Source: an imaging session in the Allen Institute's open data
# A motor cortex neuron that returns when the water stops

For nine minutes, a mouse could earn water only by activating one particular neuron in its motor cortex, and it nearly always failed. The experimenter handed the job to a second neuron on easier terms, water began to flow, and the first cell fell almost silent. Then the water was shut off, twice, for a little over a minute. Both times the abandoned cell came back with large bursts.

It is tempting to say that the cortex was retrying an old solution. The rest of the session favours a different account. The abandoned cell was most active when the mouse was holding back from the spout, and it also returned near the end, when water was plentiful but the mouse was losing interest. It seems to belong to a state of low engagement with the reward. The second neuron meanwhile kept doing its job, paid or unpaid.

## The circuit and the task

The 20 neurons followed here lay 125 micrometres deep in primary motor cortex, probably in upper layer 2/3. Cells in this layer combine input from other cortical areas and the thalamus, and excite the deeper neurons that send commands out of the cortex. The mouse, a four-month-old female, carried the red calcium indicator jRGECO1a in a line that labels mainly excitatory neurons. A green indicator had also been targeted to its noradrenaline axons, but the traces available here are from cell-body-sized regions, which I take to be cortical neurons.

The task is a single-neuron brain-computer interface. At the start of a trial the water spout retracts and a go cue sounds. Whenever the target neuron's fluorescence exceeds a fixed threshold, the spout steps toward the head-fixed mouse. If it covers 6 millimetres within 10 seconds, the next lick releases water. Other work with this task shows that mice raise the target's activity within tens of trials while most surrounding cells change little (Daie and colleagues, bioRxiv, 2026).

The first target, with a threshold about 80% above its resting level, brought the spout in on 5 of 40 trials. The second, needing only about 40%, did so on 236 of 245 over the following 27 minutes. Its fluorescence predicted each trial's duration closely (rank correlation 0.93, against at most 0.40 for any other cell), which confirms that it was in control. During two dry spells, lasting 70 and 90 seconds, the spout still moved but 12 successive drops were withheld. In the last 15 trials the mouse slowed and gave up, leaving the final two drops unclaimed.

Below, "signal" is the percentage by which fluorescence exceeds a cell's resting level, and changes in it are given in percentage points. An "event" is a transient exceeding 50%, probably a burst of spikes.

## The abandoned cell came back in both dry spells

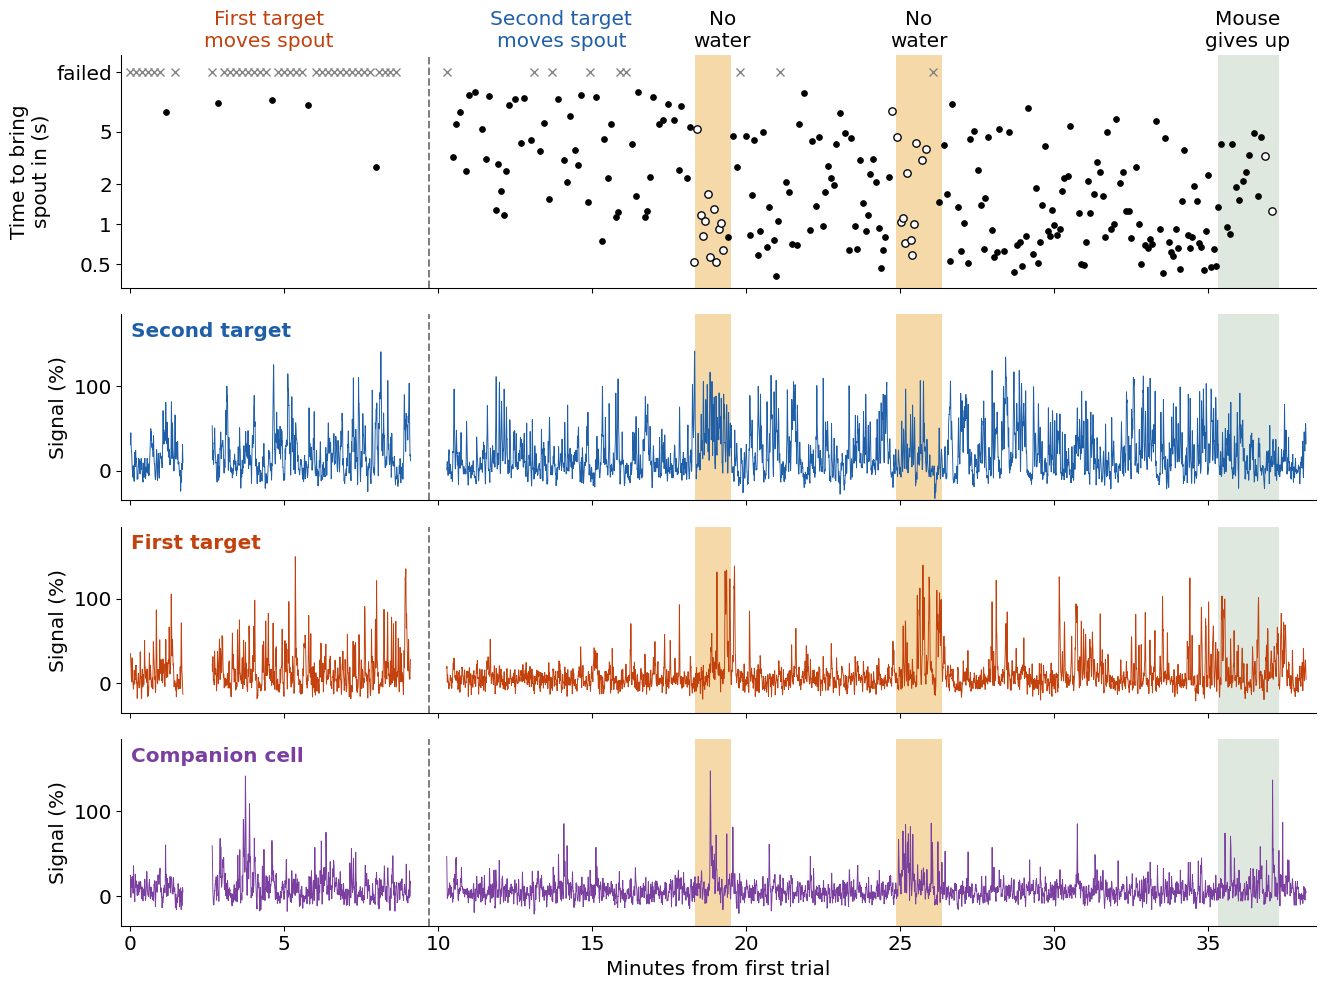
The top panel shows every trial, with open circles for arrivals that yielded no water. The traces beneath follow both targets and a third cell, the companion, which never controlled anything that day.

While it was in charge and failing, the first target produced 7.9 events a minute. In the eight minutes after the switch, as the supply rose from 0.6 to 6.4 drops a minute, it produced 1.2, whereas the typical cell slowed by only a third. The first target's rate climbed to 5.1 in the first dry spell, dropped to 1.7 when water resumed, and climbed to 9.3 in the second. The companion followed the same course, going from 3.4 events a minute to 0.9, then 5.1, 0.7 and 8.0.

These were the only two of the 20 cells whose dry-spell change clearly exceeded their ordinary slow fluctuations (p < 0.01 for each, allowing for the number of cells). Their mean signals rose by 19 and 12 points over the surrounding minutes. Brain movement and activity shared with the other cells accounted for at most a quarter of either rise.

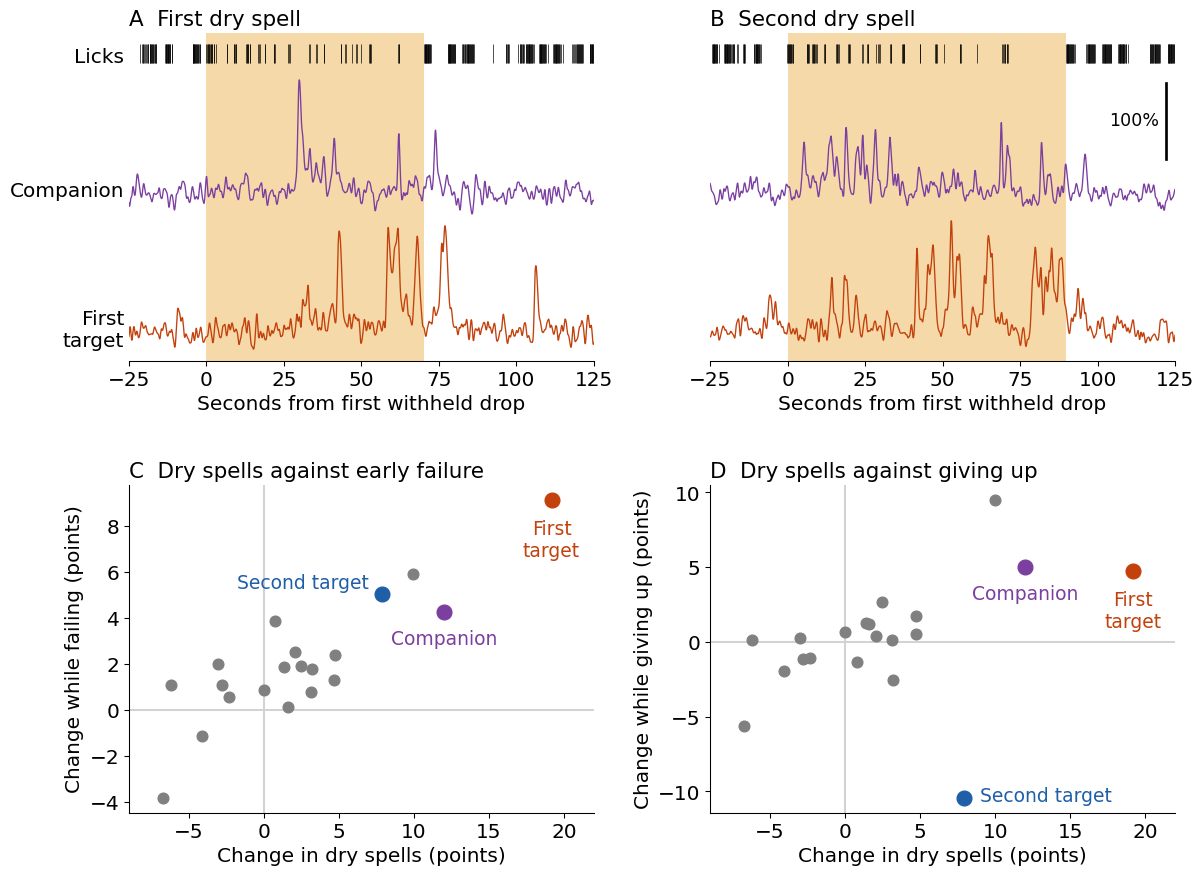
The first target came back slowly (panels A and B). Its first events came 33 and 14 seconds into the spells, and its first above 100% at 43 and 42 seconds, after about nine missed drops. The companion led on both occasions. Half of its events had occurred by 37 and 25 seconds, whereas the first target reached its halfway mark at about 60 seconds each time.

Neurons in monkey motor cortex are known to fire more after a single unrewarded trial (Ramkumar and colleagues, PLoS One, 2016). The first target behaved differently, ignoring the first missing drop in both spells. It may follow an input that builds over tens of seconds, such as a declining expectation of water.

## Its return looks more like a state than a memory

Animals often go back to a previously rewarded action when a newer one stops paying, a phenomenon called resurgence (Shahan and colleagues, Journal of the Experimental Analysis of Behavior, 2025). Three observations weigh against resurgence here, although either cell could have been rewarded on earlier days.

First, the abandoned cell produced nine events in the 84 seconds before it earned its first drop, and it earned only five that day. The companion earned none and returned all the same.

Second, the first target fired when there was nothing left to fetch. The mouse normally licked about 0.1 seconds after the spout arrived, but on 12 trials after the switch it waited more than a second. Nine of those fell in a dry spell or on the trial that ended one. During these waits the cell's signal averaged 56%, against 12% overall. It fell from 71% just before the lick to 13% a second later, although three of the bursts had faded before the mouse licked.

Third, the cell also returned while water was available. It produced 4.7 events a minute over the nine minutes after the second dry spell, when the mouse licked less per drop but still collected promptly, and 8.2 as the mouse gave up.

The wider population showed a similar correspondence (panels C and D, where each dot is a cell). Among the 19 cells other than the second target, those that rose most in the dry spells had tended to rise most during the early period of failure (correlation 0.86). They did so again as the mouse gave up (0.75). Randomly placed spells seldom matched so well (p < 0.01 and p = 0.02). The second target was the exception, falling as the mouse gave up, and including it lowers the second correlation to a non-significant 0.45. Counting only moments without licking, the match to failure held at 0.74, while the match to giving up shrank to 0.34.

The first target's return is hard to separate from the waiting itself. The waits filled a fifth of the dry spells but held nearly two-thirds of its rise. Not every pause in licking would do: 4 to 8 seconds after the last lick, its signal was 8% during early plenty and 16% between the spells, against 71% and 40% within them. But most of those dry moments were waits at an arrived spout, and in the remainder the signal was only 17%.

My reading is that the cell is driven during pauses when the spout has lost value, whether through failure, withheld water or satiety. That drive could be a motivational signal. It could equally accompany something the mouse does at such times, such as shifting its paws or grooming, which would be unsurprising in motor cortex. No video or pupil record was available to decide.

## The second target kept working without pay

Licking adjusted to the dry spells within two or three trials. The mouse made about 14 licks in the two seconds after a real drop. In both spells it made 11 on the first dry trial, and the median over all dry trials was 3.5. The first real drop restored the count at once, to 16 and 15.

The second target showed no comparable collapse. It delivered the spout on 24 of the 25 trials in the dry spells, taking a median of 1.0 seconds in the first and 1.8 in the second. The rewarded trials between the spells took 1.7 seconds.

In the first spell its event rate actually tripled, from 6.1 to 17.9 a minute, and the sharpest improvement of the session fell at that point. This resembles the surge of effort that often follows the loss of a reward, but the timing is ambiguous. Two large bursts came in the five seconds before the first drop was withheld. The cell then spent ten seconds at its usual level, surged after the second missing drop, and subsided when water returned. The second spell produced no surge (6.7 events a minute, against 7.8 beforehand), and its last four trials took at least 3 seconds or failed.

Licking is probably sustained by the immediate feel of water in the mouth, while the target is driven by trial events that continued through the dry spells. Twelve unpaid trials were too few to break that link. A longer drought might have done so.

## The second target came to fire as the trial began

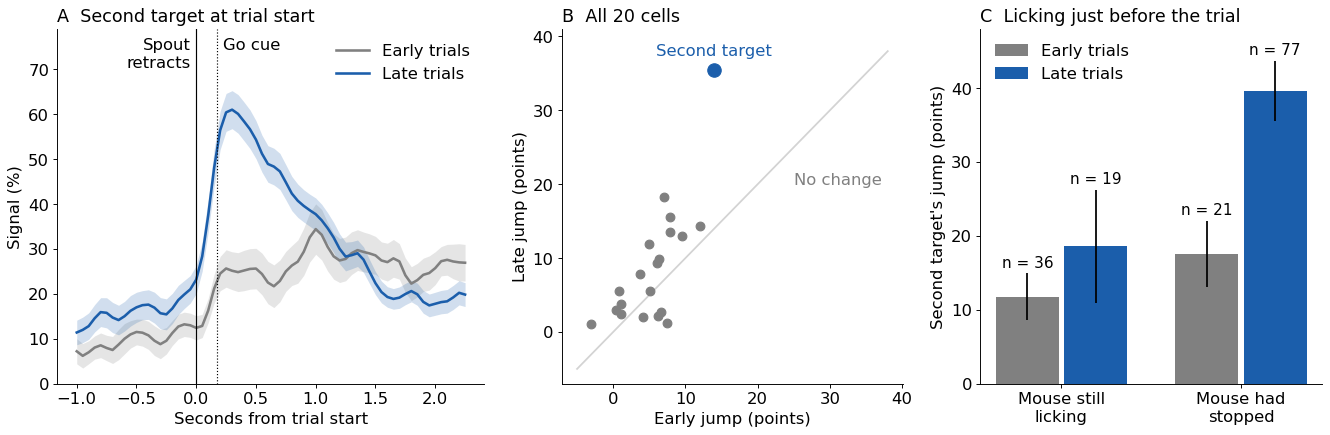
Over its first 58 trials in control, the second target needed a median of 4.8 seconds to bring in the spout. In the 96 late trials between the second dry spell and the final slowdown, it needed 0.9 seconds.

The clearest change was a burst at the start of the trial (panel A). The jump in signal over the first 0.8 seconds grew from 13 to 35 points (p = 0.0003). The other cells gained a median of 3 points, and none gained more than 12 (panel B). The timing was useful: had late trials started at random nearby moments, the same activity would have taken 2.0 seconds to deliver the spout.

The burst began about 0.1 seconds after the spout started to retract, roughly one imaging frame before the go cue. Its likely trigger is the sound or feel of the departing spout, or a quick movement in response. It was not new. Before the cell had any control, it jumped 36 points on the five trials that followed a success, when the spout withdrew the full distance, and 2 points after failures.

The burst was also weaker when the mouse had licked in the preceding second, as it had on 63% of early trials but only 20% of late ones (panel C). Shorter drinking could thus explain about a third of the growth. The rest could reflect a stronger route from the departing spout to this cell, or simply greater readiness, since the jump fell back to 16 points as the mouse gave up. Daie and colleagues found that local connections in motor cortex change with this task, but a change upstream would look the same here.

The score itself overstates learning. The jump in success at the switch, from 13% to 90% of trials, required none. The second target's activity during the first 40 trials would already have won 21 of them under its later threshold. The whole field was also about 20% brighter after the switch, and at that brightness the cell would have won 35.

The field then brightened by a further 8%, lifting the cell toward its fixed threshold. Without that drift, the simulated time per trial still falls from 5.0 to 1.3 seconds. The second target's own resting level, however, rose by 23%, more than any other cell's. Removing all of that leaves a fall from 5.7 to only 3.8 seconds. The extra glow could be steady firing, and so part of what was learned, or it could be optical.

## The circuit marks the start of licking and quietens once the spout is in

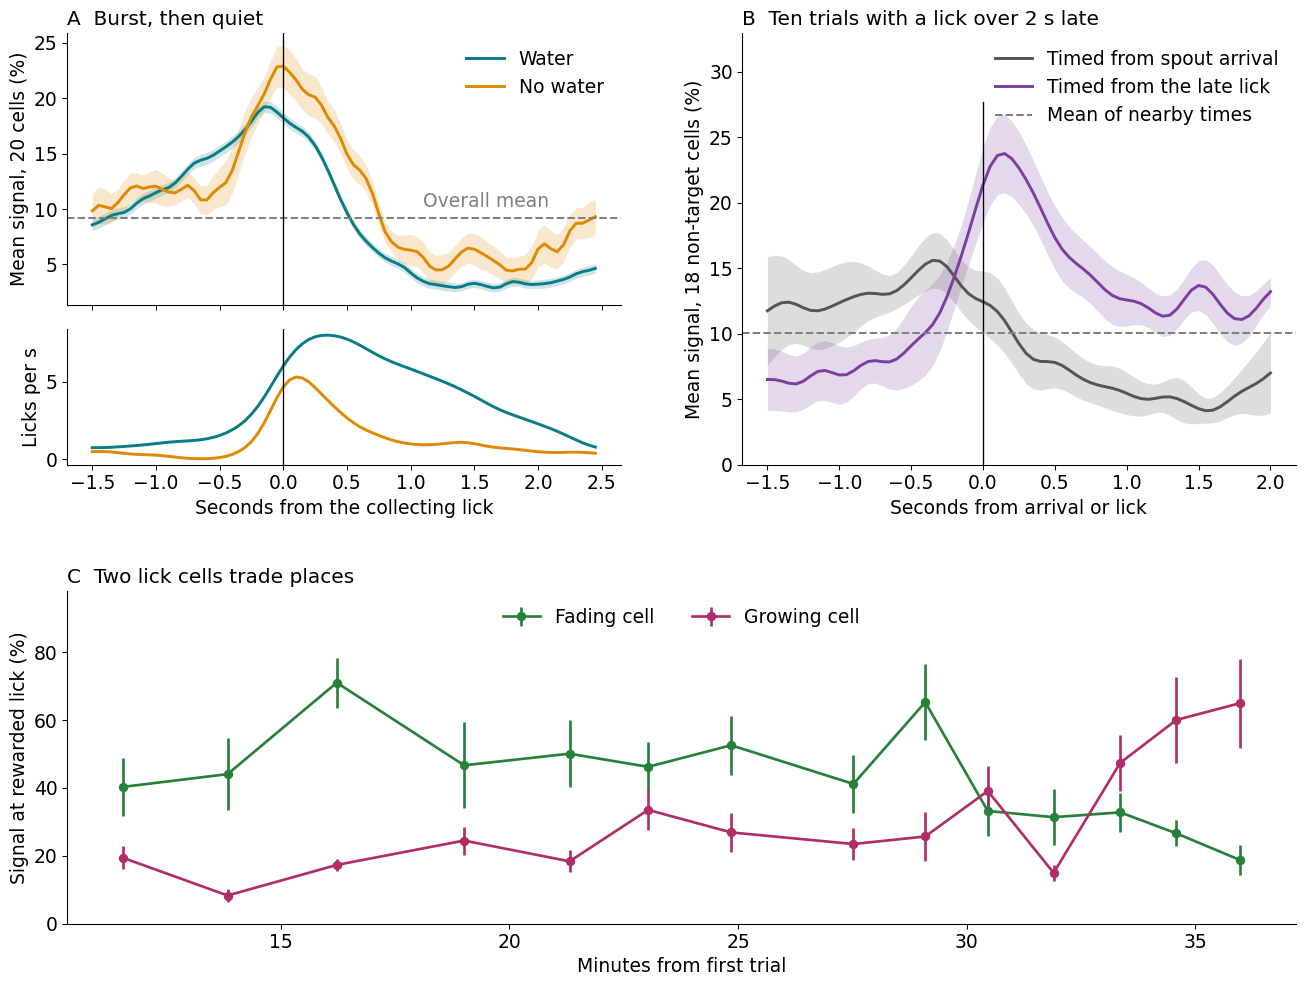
Around the lick that collected the water, 18 of the 20 cells were more active than at random nearby times. One to two seconds later, with the mouse still drinking, 18 were less active than chance and none was more active. The mean signal fell from 18% to 3% (panel A). Events dropped to 0.9 per cell per minute, a third of the overall rate. Light from surrounding fibres probably inflates the count of participating cells, but the loss of large events indicates a real lull.

Neither phase requires water. On dry trials the mean signal averaged 21% around the lick and fell to 6%. On the 16 with no licks at all in the quiet period, it fell to 5%, against 12% at random nearby times. Brain movement is an unlikely cause, since the tissue shifted about 1.3 micrometres with drinking and only 0.2 on dry trials.

The two phases came apart on ten trials when the mouse waited more than two seconds to lick (panel B). Leaving aside the two targets, the burst stayed with the lick, averaging 21%, but the lull followed the spout's arrival. The signal was 5% one to two seconds after arrival and 12% at the same delay after the lick, a difference in the same direction on all ten trials.

Eight cells also fired at the start of lick bouts that earned nothing, most of them made before the spout had arrived. The strongest responded about equally to fruitless bouts and to collecting ones (43 and 42 points).

These neurons thus appear concerned with launching the act of collection. Rhythmic licking is known to be generated in the brainstem, and it continued while they were quiet. Since the lull can precede the burst, it more likely reflects a withdrawal of drive once the spout is in than inhibition recruited by the burst. The task may also encourage it, since a trial cannot end until the target has quietened.

## Two lick cells traded places late in the session

The burst at the collecting lick changed its membership (panel C). Between the first 52 rewards after the switch and the last 30, one cell's signal at that lick faded from 52% to 24%. Another's grew from 17% to 63%. These were the largest changes in each direction, and they came mostly in the last six minutes of work. Over the same comparison, licks per drop fell from 13.5 to 8.5.

Bleaching or a general loss of arousal would not readily push two cells in opposite directions. A drift in focus might, but the dry trials, which came well before the crossover, had already shifted each cell in its later direction, to 37% and 45%. The two were uncorrelated from trial to trial (−0.06), which gives no hint that one inhibits the other.

A plausible guess is that eager and reluctant licks draw on different inputs, or involve different postures, and so recruit different neurons. Satiety is itself an inference here, from 210 drops delivered after the switch and a weakening response to them. Fatigue could contribute.

## Large events were rare and unevenly shared

The median cell produced 2.2 events a minute and spent about 2% of its time above the event threshold. Rates ranged from 0.3 to 8.2 a minute, and the four busiest cells, led by the second target, supplied 46% of the 1,538 events recorded after the switch. A typical event reached 73% and lasted about a second at half height, a duration that partly reflects the indicator. Pairs of cells were only weakly correlated (median 0.13).

Such sparseness is usual in layer 2/3, where strong inhibition is thought to keep most cells below threshold. These cells were hand-picked and single spikes were lost in the noise, so the figures describe bursts in a probably active sample.

## What this suggests

This is one session in one mouse, with two dry spells and an unknown training history. It shows two upper-layer motor cortex neurons raising their activity severalfold as water is withheld and the mouse hangs back, while a neighbour goes on fetching the spout.

The source of that slow influence is open. Noradrenaline is one candidate. Some neurons of the locus coeruleus, which supplies it, signal reward prediction errors to the cortex, and others are more active when mice ignore cues for reward (Su and colleagues, Nature, 2026). The axons labelled in this mouse could test that idea.

The session also suggests a reason why some neurons may be hard to train. If a cell fires mainly when reward is scarce, every success removes the condition that drives it. The first target's failure needs no such explanation: under the second target's threshold, its recorded activity would have won about 33 of its 40 trials. The idea predicts that such a cell, given an easy threshold, would succeed at first and then fade as the water flowed.

